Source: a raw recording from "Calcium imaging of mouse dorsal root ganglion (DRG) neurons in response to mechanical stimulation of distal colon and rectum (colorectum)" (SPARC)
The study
The authors keep DRGs (T12 to S1) connected to the colorectum ex vivo, in 32–34°C Krebs solution, and image whole ganglia during distension (15 and 60 mmHg), mucosal shear (20–30 ml/min) and chemical stimuli, to characterise colorectal afferents and locate them.

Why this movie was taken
One of many recordings, not chosen for what it shows. S1 ganglion, male, 18.1 weeks, zymosan group (not explained in the record). The stimulus, read from the file name, is mucosal shear (fluid flow along the lining); onset is not recorded. VGLUT2 neurons express GCaMP6f (brighter when calcium rises); few serve the colon. Widefield. Top: fluorescence as deposited, reduced in size. Bottom: same field, aligned, each spot's rise over baseline relative to its surroundings (black none, white 4%), lightly smoothed; it hides field-wide changes, and movement, focus shifts or debris can light it up. Rings or crescents there during tissue shifts are probably dust. 175 frames, 0–34.8 s, one in 12 of 2100 kept, so brief events can be missed. Scale not recorded; the record's pixel size and frame rate don't fit this file.

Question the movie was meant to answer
Do any neurons in this ganglion change calcium during colorectal mucosal shear, and if so which, where and when?

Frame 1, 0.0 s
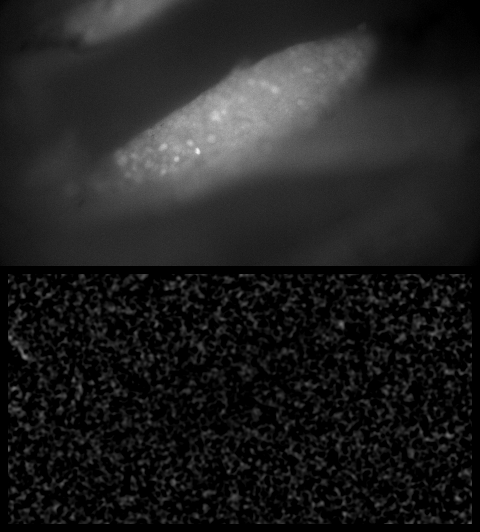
The S1 dorsal root ganglion holds the cell bodies of sensory neurons whose single axon splits, one branch running to the periphery and the other into the spinal cord. At this sacral level, colorectal afferents travel mainly through the pelvic nerve. Fluid shear along the mucosa should open mechanically gated channels in endings near the lining, and the resulting spikes travel toward the cord and can invade the soma, where voltage-gated calcium channels open and GCaMP6f brightens. A responding neuron should therefore rise within a fraction of a second and decay more slowly, while neurons serving skin, muscle or other viscera stay quiet.

The ganglion is now at baseline. Many round somata show through its capsule, most distinctly crowded at one tapered end, over a haze from out-of-focus cells and fibres. A few somata and one small, very bright spot stand out, but steady brightness can reflect more indicator, better focus or high resting calcium, perhaps from injury, so it does not show firing. Above scattered noise, the rise map holds one faint soma-sized spot, toward the end away from the crowded somata, and an edge streak that lies outside the ganglion. A single frame cannot tell whether the spot is neuronal. Whether shear has begun is unknown.

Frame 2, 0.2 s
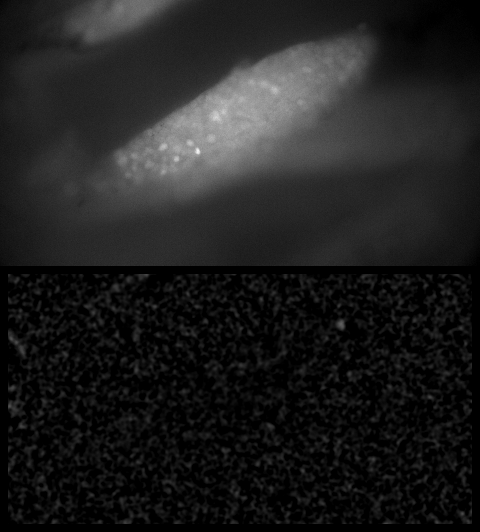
One soma-sized spot in the ganglion, toward the end opposite the crowded somata, stays slightly above its own baseline, by roughly 1–2%. It stands out more than at 0.0 s mainly because the surrounding noise has fallen, so this is not evidence of a new calcium rise.

If the spot is a neuron, it may be carrying residual calcium from firing before the recording began, since extrusion and buffering clear somatic calcium more slowly than spikes load it. Ongoing low-rate firing is equally possible, as is a slight focus difference over a cell that is hard to pick out in the raw image. Without the shear onset, it cannot be called a shear response. A decay, or repeated transients confined to this cell, would favour neuronal activity. The other visible somata show no distinct change.

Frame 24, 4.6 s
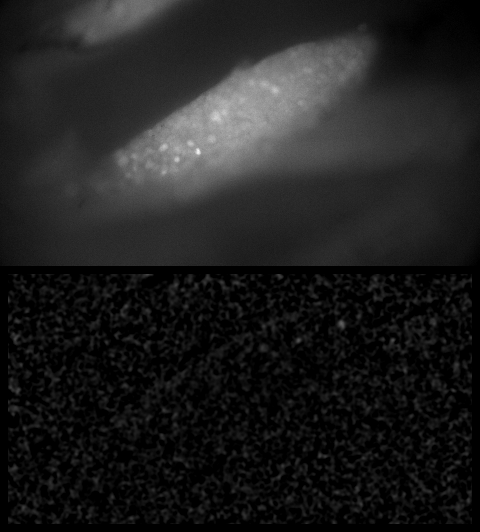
The ganglion shows no clear new calcium response over these 4.4 seconds. The one slightly raised spot, toward the end away from the crowded somata, holds at about 1–1.5% throughout, with neither a sharp rise nor a clear decay.

That persistence weakens my suggestion of residual calcium from a brief burst before the recording. In another S1 ganglion of this study, a soma that rose by 8% lost about two-thirds of the rise in 0.6 s. If the spot is a neuron, steady low-rate firing or slow calcium clearance after a long discharge would fit better, but a small, fixed focus difference would look the same.

The ganglion, which had only crept slowly, begins small irregular shifts at 4.0 s, all its somata moving together. Something is now tugging on the tissue, possibly the first flow in the colorectum. Two fainter spots nearer the middle of the ganglion at 4.6 s barely exceed the noise and would need to persist or grow to count as activity. No soma rises abruptly with the shifts.

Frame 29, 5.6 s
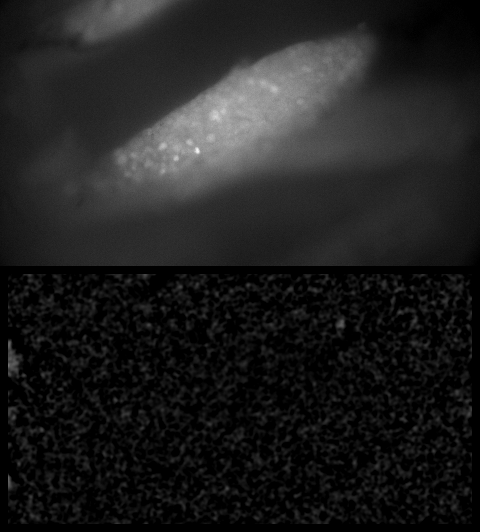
The whole ganglion is jolted at 5.6 s, its somata moving together by about an eighth of a soma's width, after smaller shifts since 4.0 s. This probably marks flow in the colorectum pulling on the attached nerve. In an L6 ganglion of this study recorded during shear, a similar displacement came within about half a second of many somata brightening. A gut contraction is less likely if the bath held nifedipine, as in a closely similar earlier preparation (PMC6513768), but bath movement remains possible. The irregular patches that brighten from about 5.0 s at the edge of the field lie outside the ganglion and are not neuronal calcium.

No soma here shows a new calcium rise with the jolt. The two fainter mid-ganglion spots from 4.6 s are gone, so they were probably noise rather than neurons beginning to fire. The slightly raised spot toward the end away from the crowded somata persists, still without a spike-like rise or a steady decay, so tonic activity and a fixed focus difference both remain possible. If shear has begun, it has not yet driven detectable somatic calcium entry here.

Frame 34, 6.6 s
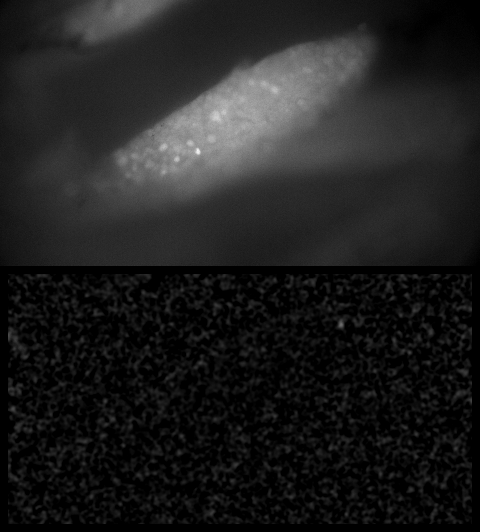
The ganglion is being jolted repeatedly: a second movement at 6.2 s follows the one at 5.6 s, and each time the somata spring back together within 0.2 s. Repeated pulls of this kind fit pulsing flow or a moving colorectal wall transmitted along the nerve better than a single passing disturbance, though the source is not visible. The patches beyond the tapered end faded by about 6.2 s without any soma brightening alongside them.

The neurons still show no new somatic calcium rise, so none can yet be called shear-responsive. The slightly raised spot toward the opposite end persists, with only small fluctuations. Its survival through the jolts shows that it does not follow these sideways movements, but does not exclude a slower focus difference. If it is a neuron, low-rate ongoing firing or sustained calcium elevation remains plausible, and nothing links it to shear. Silence elsewhere, if shear is running, fits a ganglion in which few cells serve the colon.

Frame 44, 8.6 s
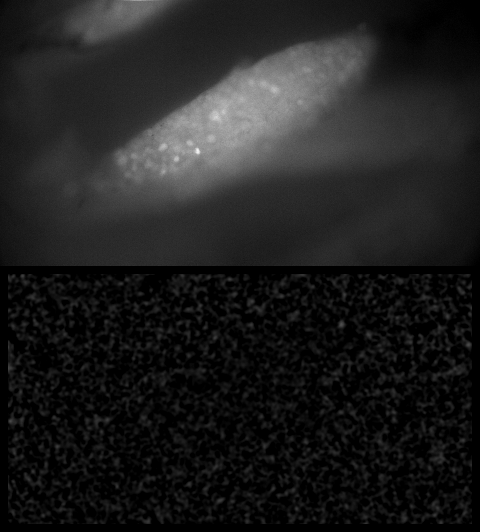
The ganglion keeps being pulled in a regular rhythm, displaced at 6.8, 7.4, 8.0 and 8.6 s and returning in between, by a little less each time. Regular pulls every 0.6 s fit pulsatile flow through the colorectum or the bath better than slow gut contractions, although the sparse sampling could disguise a faster rhythm. No soma loads calcium in step with them, so mechanical disturbance of the tissue is not by itself exciting these neurons detectably, and there is again no evidence of shear-driven firing.

The slightly raised spot toward the end away from the crowded somata is dimmer by 8.6 s than at 6.6 s, at about 0.9% rather than 1.2%, though still above the noise. If the spot is a neuron, it may be firing less while pumps and exchangers clear its calcium, but the change is close to the usual flicker and a small focus drift could also produce it. Only continued decline, or a fresh sharp rise, would separate these possibilities.

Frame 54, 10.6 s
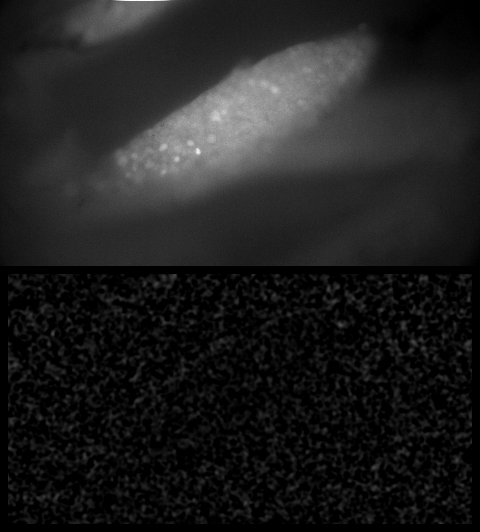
The ganglion still shows no abrupt somatic calcium rise, so no neuron here can yet be called shear-responsive. The weak spot toward the end away from the crowded somata dips to about half its early level at 9.0 s, then recovers, stands out most at 10.0–10.2 s and is weaker again by 10.6 s. This partial recovery argues against smooth calcium clearance as the only cause of its dimming.

If the spot is a neuron, intermittent low-rate firing could reload calcium as pumps and exchangers remove it. However, the swing is scarcely larger than the flicker, and it lacks the sharp rise that spikes should give.

The rhythmic pulling goes on at about 0.6 s intervals, with smaller jolts at 9.2, 9.8 and 10.4 s, and faint streaks along the ganglion's upper margin from about 10.0 s fit the edge moving slightly. The spot's slower wax and wane does not follow this rhythm. If the pulling reflects shear, several seconds of it have recruited no visible soma.

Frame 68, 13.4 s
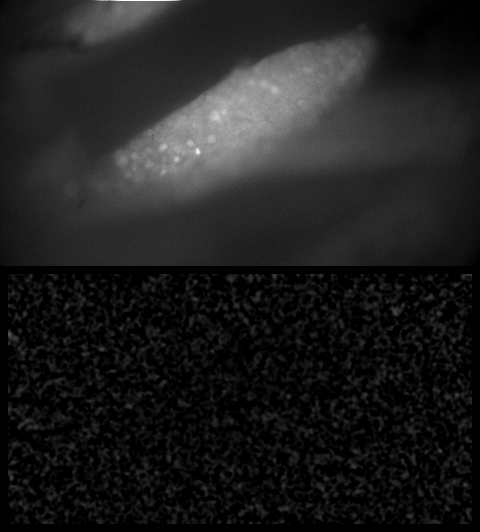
The ganglion's neurons stay at baseline, with no soma showing a sharp calcium rise over these 2.8 seconds, so there is still no evidence of a shear-driven response. The weak spot toward the end away from the crowded somata has faded further, to about 0.5% by 13.4 s, just above the noise. If it is a neuron, its firing may have lapsed long enough for calcium to be cleared. However, its small waxing and waning has never included a spike-like rise and the overall decline is far slower than a normal transient, so a focus effect is at least as likely.

The ganglion continues to be pulled roughly every 0.6 s, and the jolts are slightly stronger again by 13.0 s. A faint line follows its upper margin at 12.0 s, as a shifting edge would. No soma brightens with these movements. If they do come from flow in the colorectum, shear has not recruited enough firing in the visible cells to load their somata detectably; sparse spikes or deep-lying neurons could still be missed.

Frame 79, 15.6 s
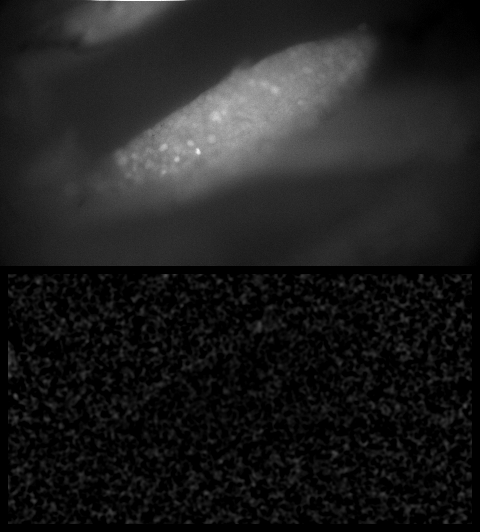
The ganglion's neurons remain at baseline, with no sharp somatic calcium rise in these 2.2 seconds, so there is still no sign of shear-driven firing. The weak spot toward the end away from the crowded somata does not strengthen and is now at the edge of the noise. If it is a neuron, it is loading very little calcium; if it was a focus effect, the tissue is settling differently.

The rhythmic pulling has become stronger, with clear jolts at 13.6, 14.2, 14.8 and 15.4 s that move all the somata together by less than a tenth of a soma's width. A faint patch appears by 15.6 s at the ganglion's upper margin, near its mid-length. It straddles the tissue edge rather than filling a distinct soma, so this movement of the capsule is the likelier cause. A neuron just under the capsule cannot be excluded; a compact rise that persists and then decays would support one. The field-edge streak lies outside the ganglion and says nothing about neuronal calcium.

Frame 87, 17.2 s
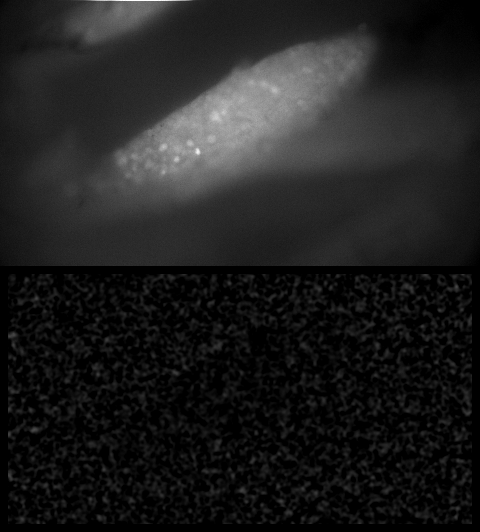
The ganglion's neurons stay near baseline, with no soma rising sharply over these 1.6 seconds, so there is still no sign of shear-driven firing. The patch at the upper margin does not persist as a compact signal. A faint line runs along that margin at 15.8 s, then fades, and by 17.2 s the tissue near the former patch reads slightly below its surroundings. A neuron clearing a calcium load would fall back toward baseline within its own outline, so this sequence strengthens the case for slight capsule movement.

The weak spot toward the end away from the crowded somata briefly returns, to about 0.8% at 16.2–16.4 s, and is lost by 16.8 s. If it is a neuron, a spike or two could do this, but the rise is far smaller than the several per cent expected of firing in a well-focused soma, and the tissue is still being jolted, at 16.0 and 16.6–16.8 s. About halfway through the recording, no visible soma is convincingly recruited, although the continued pulling suggests that the colorectal stimulus is under way.

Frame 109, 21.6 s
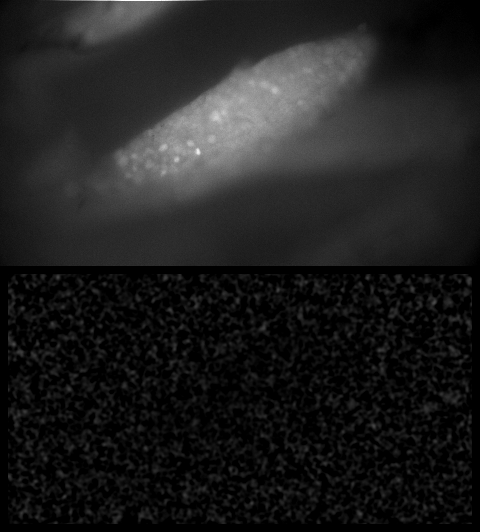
The ganglion is still being pulled rhythmically through these 4.4 seconds, roughly every 0.6 s, with strong jolts at 18.0, 18.6, 20.6 and 21.2 s. Its neurons nevertheless remain at baseline: no soma shows a sustained rise, and the bright somata keep the same pattern and relative brightness. The slight dip near the upper margin at 17.2 s is gone by 18.0 s, which fits the capsule shifting and returning better than calcium changing in a cell beneath it.

The weak spot toward the end away from the crowded somata appears only as a flicker at 17.6 s and otherwise stays in the noise, so it offers no good sign of ongoing firing. The jolts move somata by only about a tenth of their width, too little to hide a strong response. A burst raising a well-focused soma by 5% or more should have been sampled before its calcium was cleared, so such bursts probably did not occur. Single spikes, or firing in deep, blurred cells, could still be missed. If the pulling marks shear, these cells are silent while it acts.

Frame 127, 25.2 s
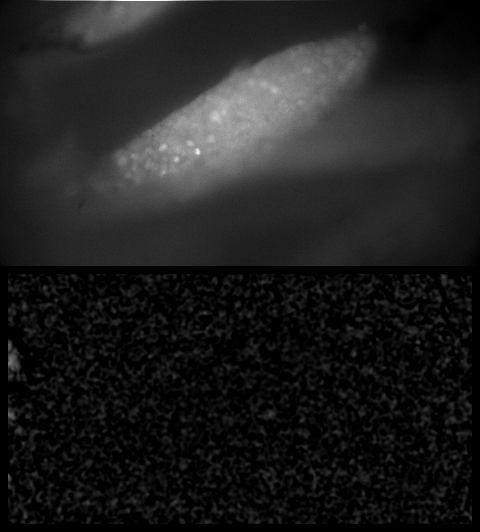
The ganglion's neurons remain at baseline, with no soma showing a calcium rise over these 3.6 seconds, so there is still no sign of shear-driven firing. The weak spot toward the end away from the crowded somata stays in the noise, which gives no support to the idea of a neuron firing tonically there.

The rhythmic pulling has not let up: the somata are displaced together at 21.8, 22.4–22.6, 23.2, 23.8 and 24.4 s and return between jolts. Such steady pacing over many cycles favours a mechanical driver, such as pulsing luminal or bath flow, over slow drift or irregular gut contraction. The patches at the field edge, beyond the tapered end and outside the ganglion, emerge by about 24.0 s and strengthen by 25.2 s; they are not neuronal. A faint mark near the ganglion's lower margin at 25.2 s barely exceeds the noise and would have to persist to count as neuronal.

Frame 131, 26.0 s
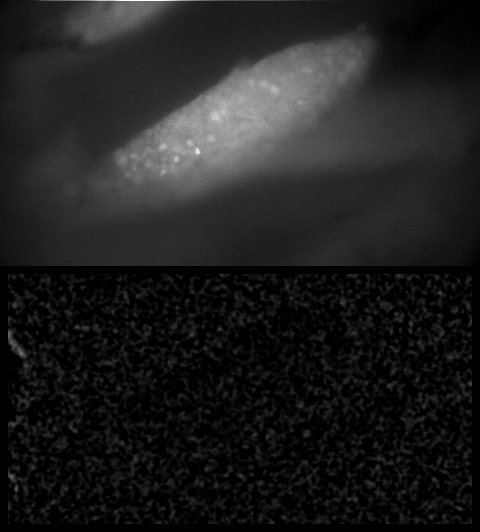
The ganglion's neurons remain at baseline over this 0.8 s, with no soma showing a sustained calcium rise, so there is still no sign of shear-driven firing. The faint mark near the lower margin is still just visible at 25.4 s but lost in the noise by 25.6 s. It never grew into a clear rise, and a well-loaded soma would usually keep a calcium tail for longer, so noise or slight movement is likelier than a neuronal transient, although a very small one cannot be excluded.

The pulling of the tissue continues, with a strong jolt at 25.4 s and a weaker one at 26.0 s, in step with the 0.6 s rhythm. The patches beyond the tapered end stay strong through 25.6 s, vanish by 25.8 s, and leave only a thin oblique streak at 26.0 s. Somatic calcium clearance is normally more gradual, so this switch, outside the ganglion, reflects the moving tissue or its alignment and not neuronal calcium.

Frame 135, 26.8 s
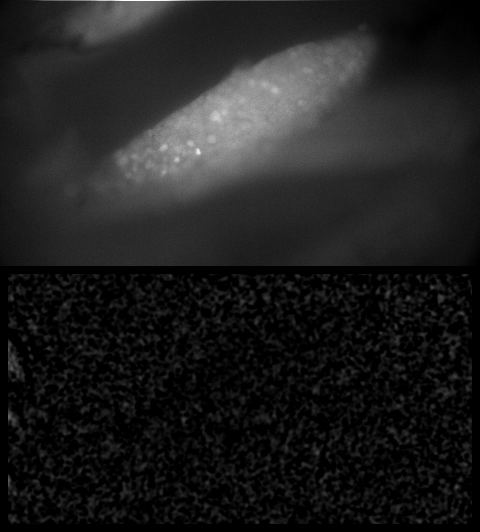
The ganglion comes to rest. At 26.2 s its somata shift together by less than an eighth of a soma's width, and the jolts that had come every 0.6 s stop; by 26.8 s the tissue sits almost still in this new position. The pulling began at 4.0 s, so it lasted about 22 s. In two other ganglia of this study recorded during shear, the tissue also moved and then shifted back after about 22 s, so this probably marks the end of flow, although no stimulus record confirms it.

The neurons remain at baseline through the change. No soma rises clearly, including at the formerly raised spot toward the end away from the crowded somata, so release of the pull excites none of them detectably, either. The oblique streak beyond the tapered end at 26.2–26.4 s and the patches that replace it at 26.8 s lie outside the ganglion and carry no information about calcium.

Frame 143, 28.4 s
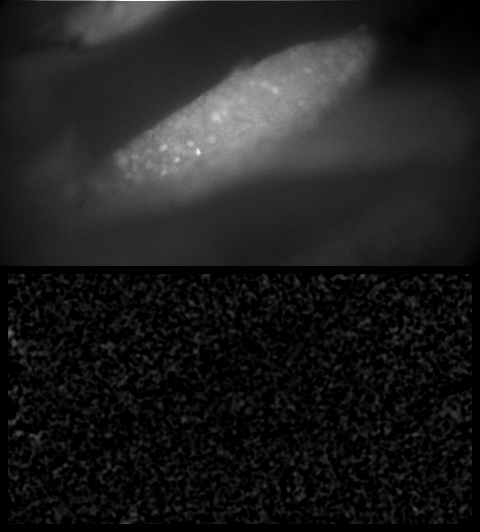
The ganglion's neurons remain at baseline over these 1.6 seconds. The formerly raised spot toward the end away from the crowded somata stays silent, so there is still no sign of shear-driven firing, nor of an after-discharge in the first two seconds since the pulling stopped.

The tissue itself is now steady, with only a very slow creep. The edge signals beyond the tapered end still wax and wane, patches persisting through 27.0 s and the oblique streak returning at 27.6–27.8 s, but the somata do not move with them. They therefore do not report rocking of the ganglion and have no bearing on the neurons. A faint rise of under 1% beside bright somata at the crowded end fits this creep displacing their outlines better than calcium entry, since it has no sharp onset. With the ganglion this still, a moderate rise in a well-focused cell should be easy to see, and none appears.

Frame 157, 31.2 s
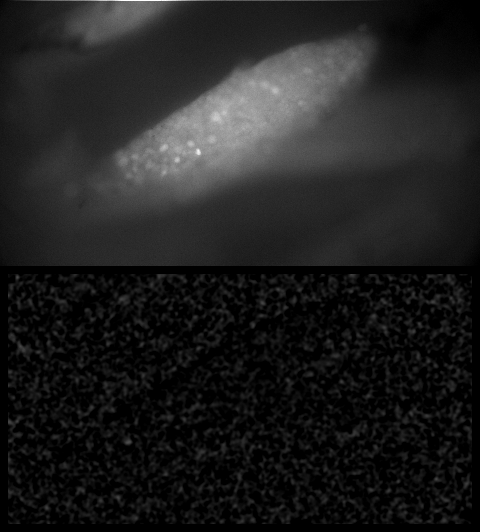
The ganglion's neurons remain essentially at baseline over these 2.8 seconds, with no established calcium response to shear. One candidate is a faint, compact rise at 31.2 s over a visible soma at the lower edge of the crowded, tapered end. It barely exceeds the noise and was not distinct at 30.8 s. If this cell has just fired, calcium entering through voltage-gated channels should leave a tail lasting into later frames. Noise or a slight displacement of its bright outline would look similar and vanish sooner.

A second weak patch, under 1%, emerges from about 28.6 s near the opposite end, roughly one soma's width from the formerly raised spot, which itself stays dark. Its gradual, flickering rise beside a fading neighbour fits slow tilting or refocusing of that end of the tissue better than two neurons changing in opposite directions, though that is not excluded. The ganglion as a whole only creeps, so the oblique streak outside it, clear at 29.8–30.2 s and weak by 31.2 s, is not a sign of renewed pulling.

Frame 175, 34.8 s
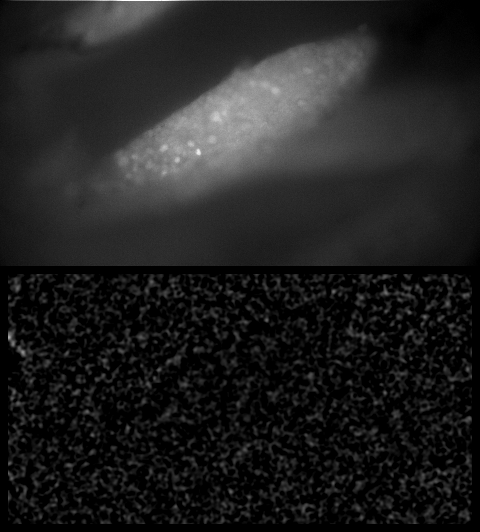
The ganglion's neurons end the recording at baseline, with no established calcium response to shear. The candidate soma at the lower edge of the crowded, tapered end is already lost in the noise at 31.8 s and does not return. A GCaMP6f transient from a strong burst should have left a tail beyond 0.6 s, so noise or slight displacement is likelier, although a very small transient cannot be excluded. The weak patch beside the formerly raised spot, near the opposite end, persists at under 1% without a sharp onset, as slow focus change would give. The overall grain at 34.8 s is coarser inside and outside the ganglion alike, as at 0.0 s, so it is noise rather than recruitment of many neurons. The tissue stays still apart from a slow creep.

Across the 35 s, no visible soma shows a convincing shear-evoked rise, although the tissue was pulled rhythmically from 4.0 to 26.0 s, probably while flow was on. In a closely similar preparation, only 8.3% of 791 colorectal afferents lay in S1, and about a fifth of those responded to shear (PMC6513768), so a ganglion with no visible responder is unsurprising. Deep cells or sparse spikes could still be missed, so this does not show that the ganglion lacks shear-sensitive afferents.

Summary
Colorectal afferents have their cell bodies in this S1 ganglion and endings in the gut wall. Mucosal shear should open mechanically gated channels there; spikes reaching the soma would then admit calcium through voltage-gated channels and brighten GCaMP6f. No visible soma showed that sequence convincingly in 35 s. The clearest event was mechanical: the ganglion began to shift at 4.0 s, was jolted at 5.6 s by about an eighth of a soma's width, was then pulled roughly every 0.6 s, and came to rest at 26.2 s. Somatic calcium did not rise with it. One weak, soma-sized spot, toward the end away from the crowded somata, was about 1–2% above baseline at 0.0–6.6 s and then faded unevenly, recovering partly at 10.0–10.2 s and briefly at 16.2–16.4 s. It had no sharp onset and kept dimming slowly to the end while a patch one soma's width away slowly brightened, so slow focus or tilt change is likelier than firing. Brief candidates at the upper margin (15.6 s), lower margin (25.2 s) and crowded end (31.2 s) left no calcium tail. The brighter somata kept much the same relative brightness to 34.8 s.

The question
No neuron shows a convincing calcium change during shear. Shear onset is not recorded, but the pulling from 4.0 to 26.0 s probably brackets it: other shear recordings of this study show the tissue displaced for about 22 s, and in an L6 ganglion many somata brightened within about half a second of the displacement. On that reading, the S1 cells here had a few seconds of baseline, some 22 s of stimulus and nearly 9 s of recovery, all without a response. A firing soma in another S1 ganglion rose by 8–10% and lost most of that within a second; a 5% rise in a well-focused soma would have stood out here, but rises of 3% could sometimes be missed and smaller ones, deep cells or single spikes usually would be. A silent S1 ganglion is not surprising, since in a closely similar preparation S1 held 8.3% of 791 colorectal afferents, about a fifth of them shear-sensitive (PMC6513768). The movie does not show that S1 lacks shear-sensitive afferents.

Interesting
1. The weak spot's slow fading could reflect spontaneous firing that lapsed, perhaps in a sensitised afferent, since intracolonic zymosan causes colorectal hypersensitivity in mice (PMC3477568). Confidence is low, because its decline is far slower than a normal transient and its neighbour changes the opposite way. The unsampled frames, a longer pre-stimulus baseline, a second focal plane, and tetrodotoxin to block many of the spikes would test it.

2. A few somata, and one spot smaller than most somata, stay bright without fluctuating. They may hold more indicator or high resting calcium from injury; the small spot could instead be an autofluorescent cell or debris. Confidence that steady brightness is not firing is moderate; its cause is unknown. A calcium-insensitive excitation wavelength, a viability dye and high-potassium challenge would help separate these.

3. The ganglion is pulled about every 0.6 s for 22 s, then stops. The movement is certain; a pulsing flow of fluid through the colorectum is a plausible source, but the sampling may disguise a faster rhythm. Gut contraction is less likely if the bath contained nifedipine, as in the earlier preparation (PMC6513768). A recorded pump signal, luminal pressure and gut video alongside the unsampled frames would identify the source and time the stimulus.

